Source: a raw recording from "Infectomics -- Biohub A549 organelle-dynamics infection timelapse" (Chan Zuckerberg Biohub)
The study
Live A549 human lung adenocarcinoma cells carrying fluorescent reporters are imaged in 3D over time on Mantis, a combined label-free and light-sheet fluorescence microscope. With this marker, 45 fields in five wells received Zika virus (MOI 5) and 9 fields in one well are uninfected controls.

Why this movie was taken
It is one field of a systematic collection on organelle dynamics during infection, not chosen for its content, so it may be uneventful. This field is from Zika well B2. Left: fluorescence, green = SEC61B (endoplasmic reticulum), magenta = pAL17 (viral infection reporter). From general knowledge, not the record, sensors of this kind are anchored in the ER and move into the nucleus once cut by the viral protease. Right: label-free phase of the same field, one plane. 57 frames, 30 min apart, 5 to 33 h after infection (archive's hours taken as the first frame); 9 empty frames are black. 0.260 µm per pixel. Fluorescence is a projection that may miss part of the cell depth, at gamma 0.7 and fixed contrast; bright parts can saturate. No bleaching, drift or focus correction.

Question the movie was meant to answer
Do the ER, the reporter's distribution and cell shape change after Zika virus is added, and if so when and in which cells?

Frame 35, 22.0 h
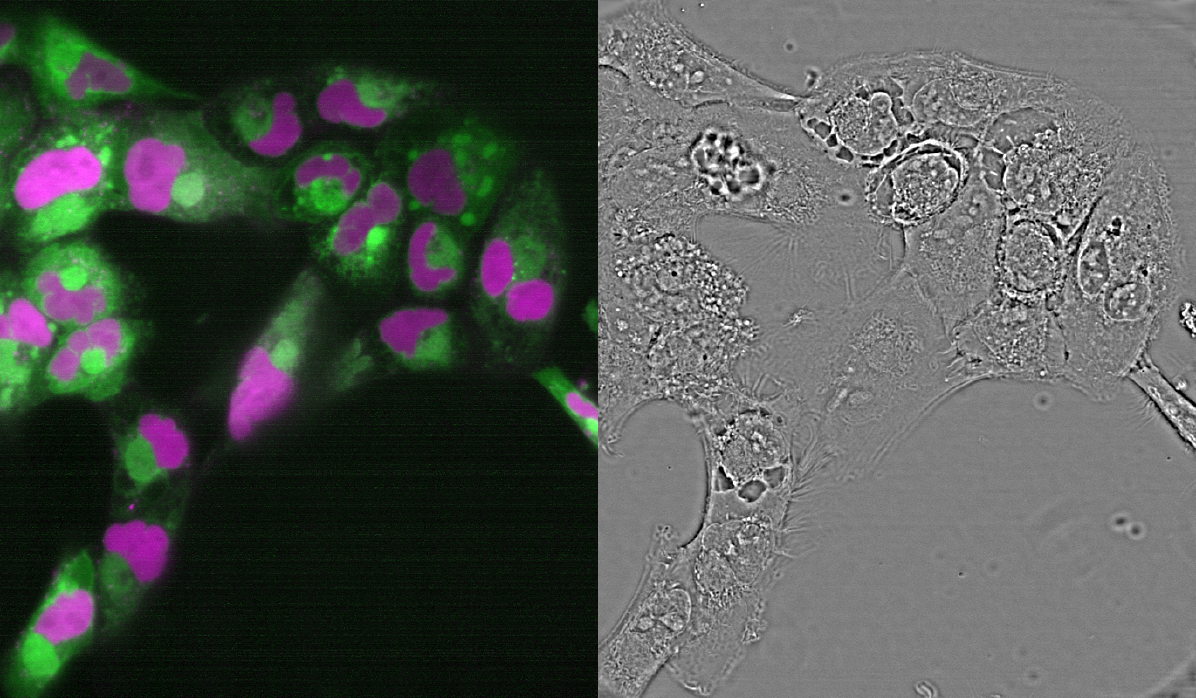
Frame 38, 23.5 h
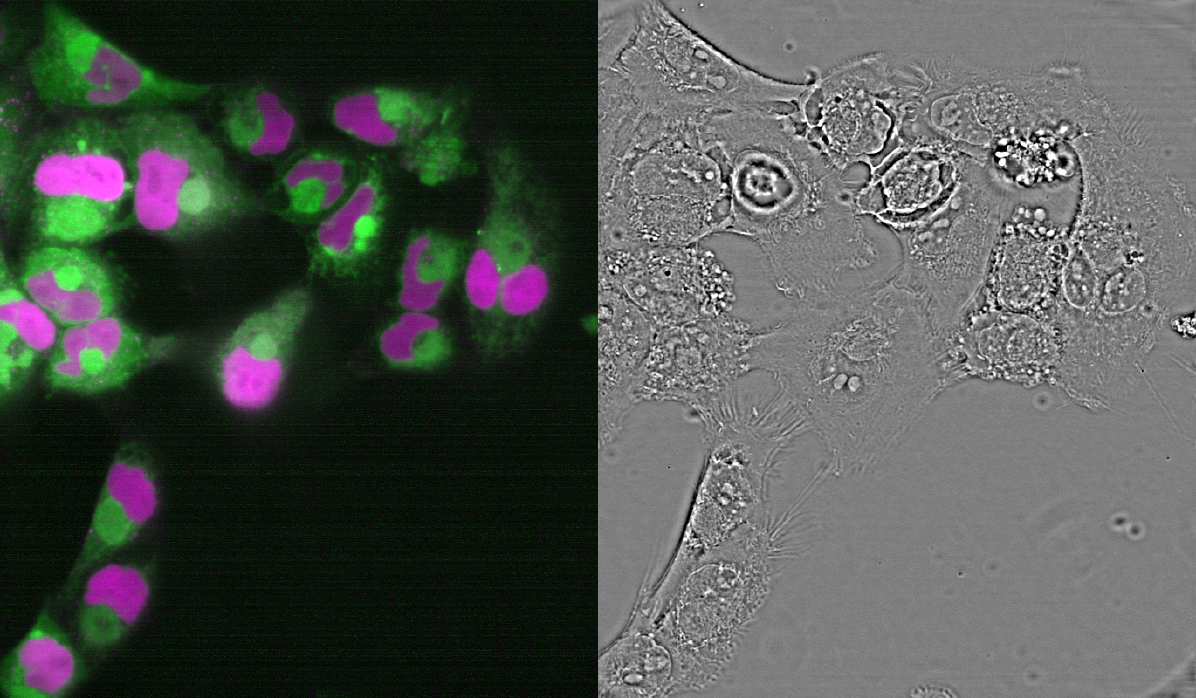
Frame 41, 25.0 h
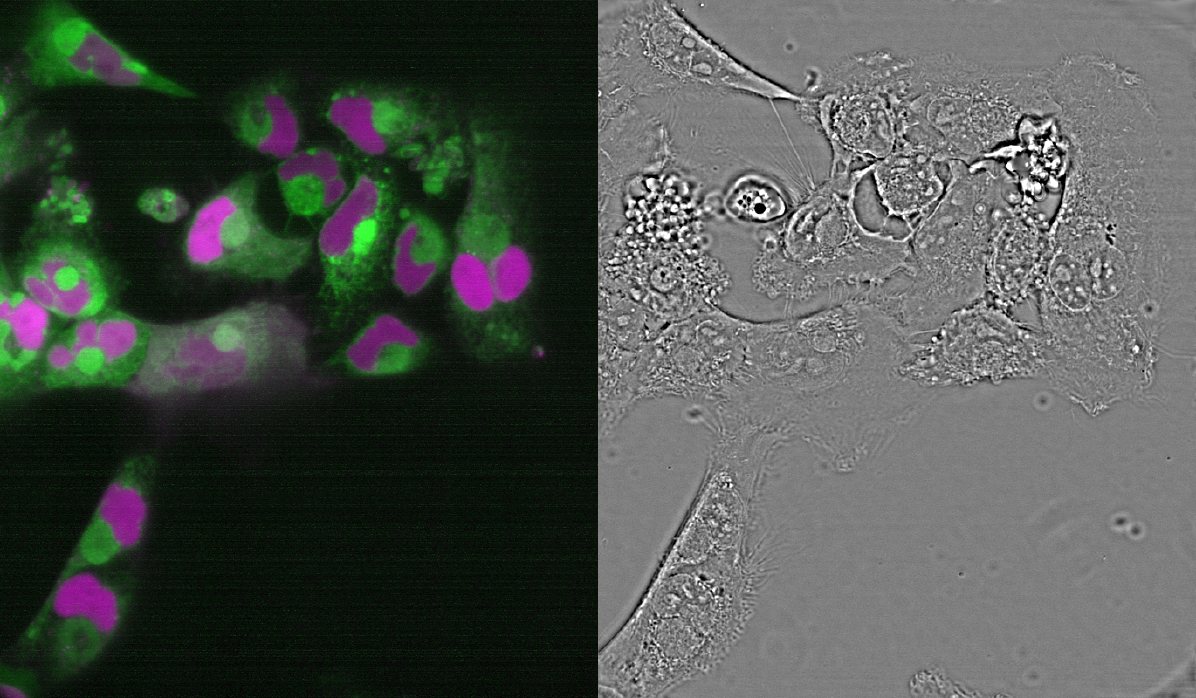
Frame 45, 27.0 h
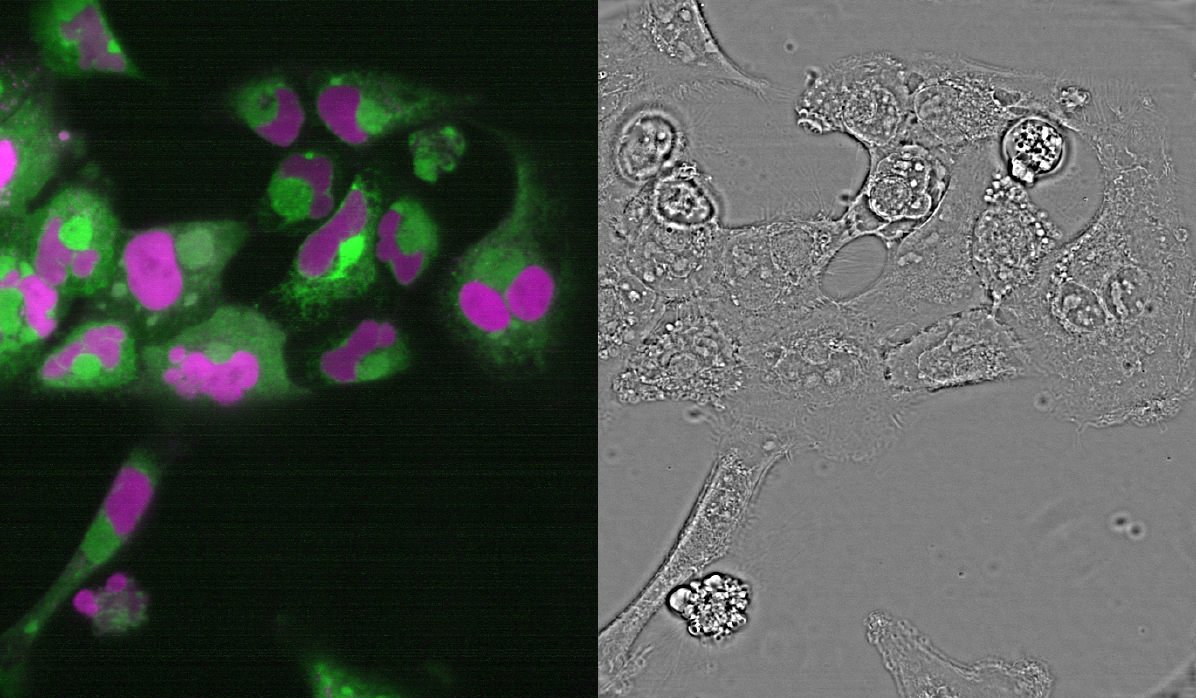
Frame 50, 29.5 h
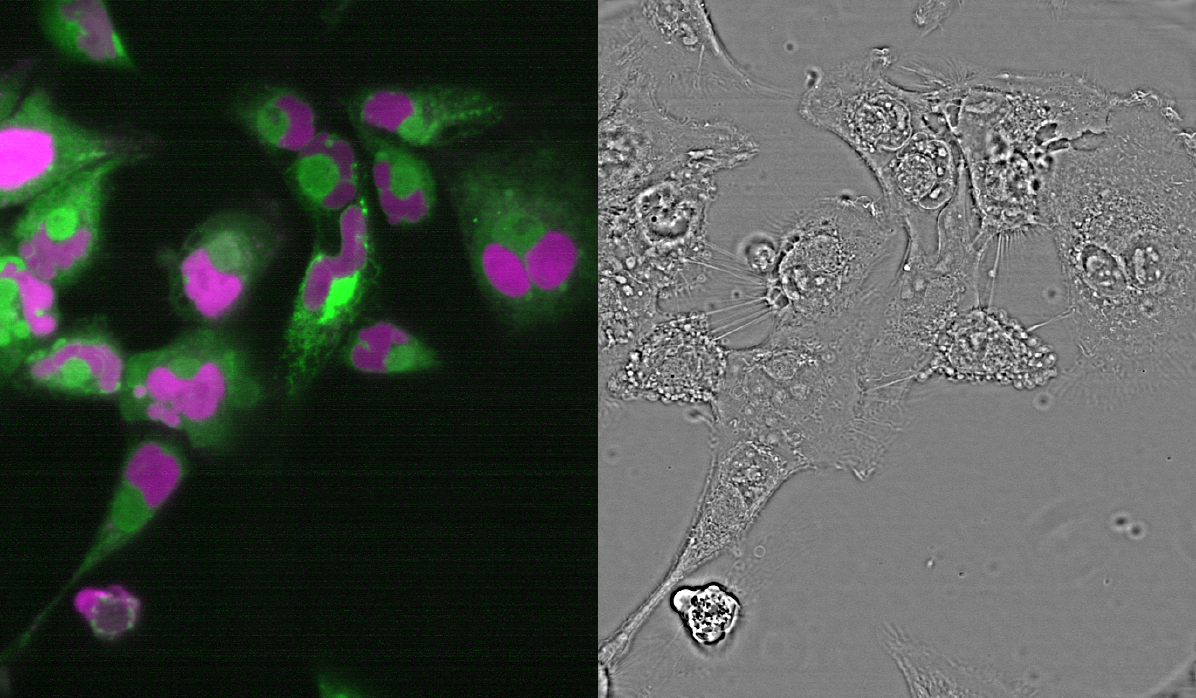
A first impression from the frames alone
An interphase nucleus empties its pAL17, refills within one interval, and then carries small lobes. Frames: the nucleus is bright and notched at 24.0 h. At 25.0 h pAL17 fills the spread cytoplasm while a dim nuclear shape and the ER spot remain. By 25.5 h the nucleus is bright again but knobbly, and small lobes persist afterwards. Knowledge: a soluble nuclear reporter spills when the envelope ruptures and is re-imported after repair. Inference: ER-mass pressure or a virus-weakened lamina may rupture the nucleus without killing the cell, which survives to 33 h. Repeated rupture could expose nuclear DNA to cytosolic sensors during infection by an RNA virus. This is one cell, and transient block of nuclear import is an alternative.

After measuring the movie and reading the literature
A nucleus in a Zika-treated well leaks once
In one human lung cell from a Zika-treated well, a fluorescent protein held in the nucleus spread through the cell in a single half-hour frame and was back in the next, without division or death by the end of the film, which is what a brief break and repair of the nuclear wall would look like.

First, what could not be tested: no raw 3D stack, fast imaging or marker of an envelope break (BAF, cGAS, lamin, second NLS protein) was available, and the control lacks a strongly nuclear reporter. Rupture is therefore inferred, and its link to infection is untested.

What is seen, in one cell: at 24.5 h the reporter fills the nucleus, at 25.0 h it is spread through the cell, and at 25.5 h it is back. Nuclear brightness goes 0.63, 0.30, 0.57, and the share outside the nucleus about 24%, 50%, 25%. The total changes by -4% during the spill, then climbs to 26% above baseline by 26.0 h, so conservation is approximate; flattening in the projection, or continued reporter production, could add to it. Windows on four neighbouring nuclei, the cell-free corner and phase sharpness show no frame-wide change.

Division is the main ordinary alternative. A spread shape does not exclude it: one A3 cell was still spread with spilled reporter half an hour before rounding. But the target refills as one nucleus in the next frame, keeps its nucleoli in place in phase, and never divides; four mitoses seen elsewhere gave dark reporter-excluding patches and daughters. Transient interphase rupture and repair is the best account, about 80%; failed import or retention without a hole remains possible.

The cause is open. Pressure from the ER ball is not favoured: new lobes appear at the opposite tip, which was already pointed, and other cells with such a ball showed no leak (uncounted). The cell was moving and spreading, so ordinary stress may suffice. The lobes themselves are weak evidence, since other nuclei are lobed without a seen leak.

Count: one event in five Zika movies, 2,962 three-frame nuclear series, with none found in the other four movies or in 555 control series. The searches miss brief or partial leaks, so this is not a rate.

There is no source paper. The nearest paper opened, PMC13761373, shows rupture, repair in 10-15 min and persistent blebs in uninfected cells. PMC7354628 shows Zika altering the envelope and nucleoporins in fixed cells. I found no live transient rupture in flavivirus infection in limited searches. What is left as new is a single instance in a Zika-treated well, and a practical caution: a cytoplasmic flash of a protease reporter can reflect lost nuclear confinement rather than lost cleavage.

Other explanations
Transient failure of nuclear import or retention without rupture (about 11%): also spills reporter and conserves it; not excluded at 30-min sampling. The speed of loss and new lobes favour rupture only weakly.
Mitosis or mitotic slippage (about 4%): spread shape alone does not exclude it, because an A3 cell at frame 32 was still spread with spilled reporter before rounding at 33-34 and dividing. Four mitoses were seen (main frames 13 and 24, A3 32-36, B4 19-21), with dark reporter-excluding patches and daughters. The target has neither, refills as a single nucleus in the next frame and keeps its nucleoli; nucleoli were not checked in the four mitoses.
Fusion with the left neighbour (about 2%): contact from frame 38-39, but its nuclear signal is stable, 1123 then 1131.
Focus, projection or splice artefact (about 2%): see checks. The projection could change apparent totals and nuclear brightness as the cell flattens, but a cell-only halving with cytoplasmic gain and recovery is hard to produce that way.
Dying cell (about 1%): reporter retained, spread to frame 57.

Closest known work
Nearest opened: PMC13761373, NLS-GFP time-lapse in uninfected MEFs, with HT1080: nuclear rupture, repair generally in 10-15 min, blebs that persist. Same: one-off loss of an NLS reporter and persisting protrusions. Differs: no virus; blebs precede rupture in >80% of resolvable cases. Left as new: one instance in a cell of a Zika-treated well, seen with a viral protease reporter.
Others: PMC7354628 (opened): Zika/dengue alter envelope and nucleoporins in fixed Huh-7 cells; cites kidney-shaped nuclei and lamin-associated NS3 with extrusion sites; no transient leak in the passages read. PMC13506004 (opened): HSV-1/HCMV envelope rupture and DNA blebbing, cytoplasmic DNA with parainfluenza virus 3, at about 3 h, tied to plasma-membrane fusion; not flavivirus. PMC9640912 (opened): FlavER, an ER-anchored NLS protease reporter in dengue; passages read report translocation, not rupture. PMC8657813 (abstract only): transient interphase rupture from compression at weak lamina. PMC12669966 (abstract only): bleb rupture varies by cell line.

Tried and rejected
One-frame dip search, linked-nucleus dip search and drop-with-ring-rise search; hits viewed in checks. All three recover the target. Main frame 24 is a mitosis; A3 frame 32 and B4 frame 19 looked like leaks and became divisions; B3 frame 10 is a moving cell. The ring-rise search missed two visible mitoses (A3 32, B4 19) and the other searches gave many false hits, so partial, sub-30-min or fast-moving-cell leaks would be missed. No rate can be given.

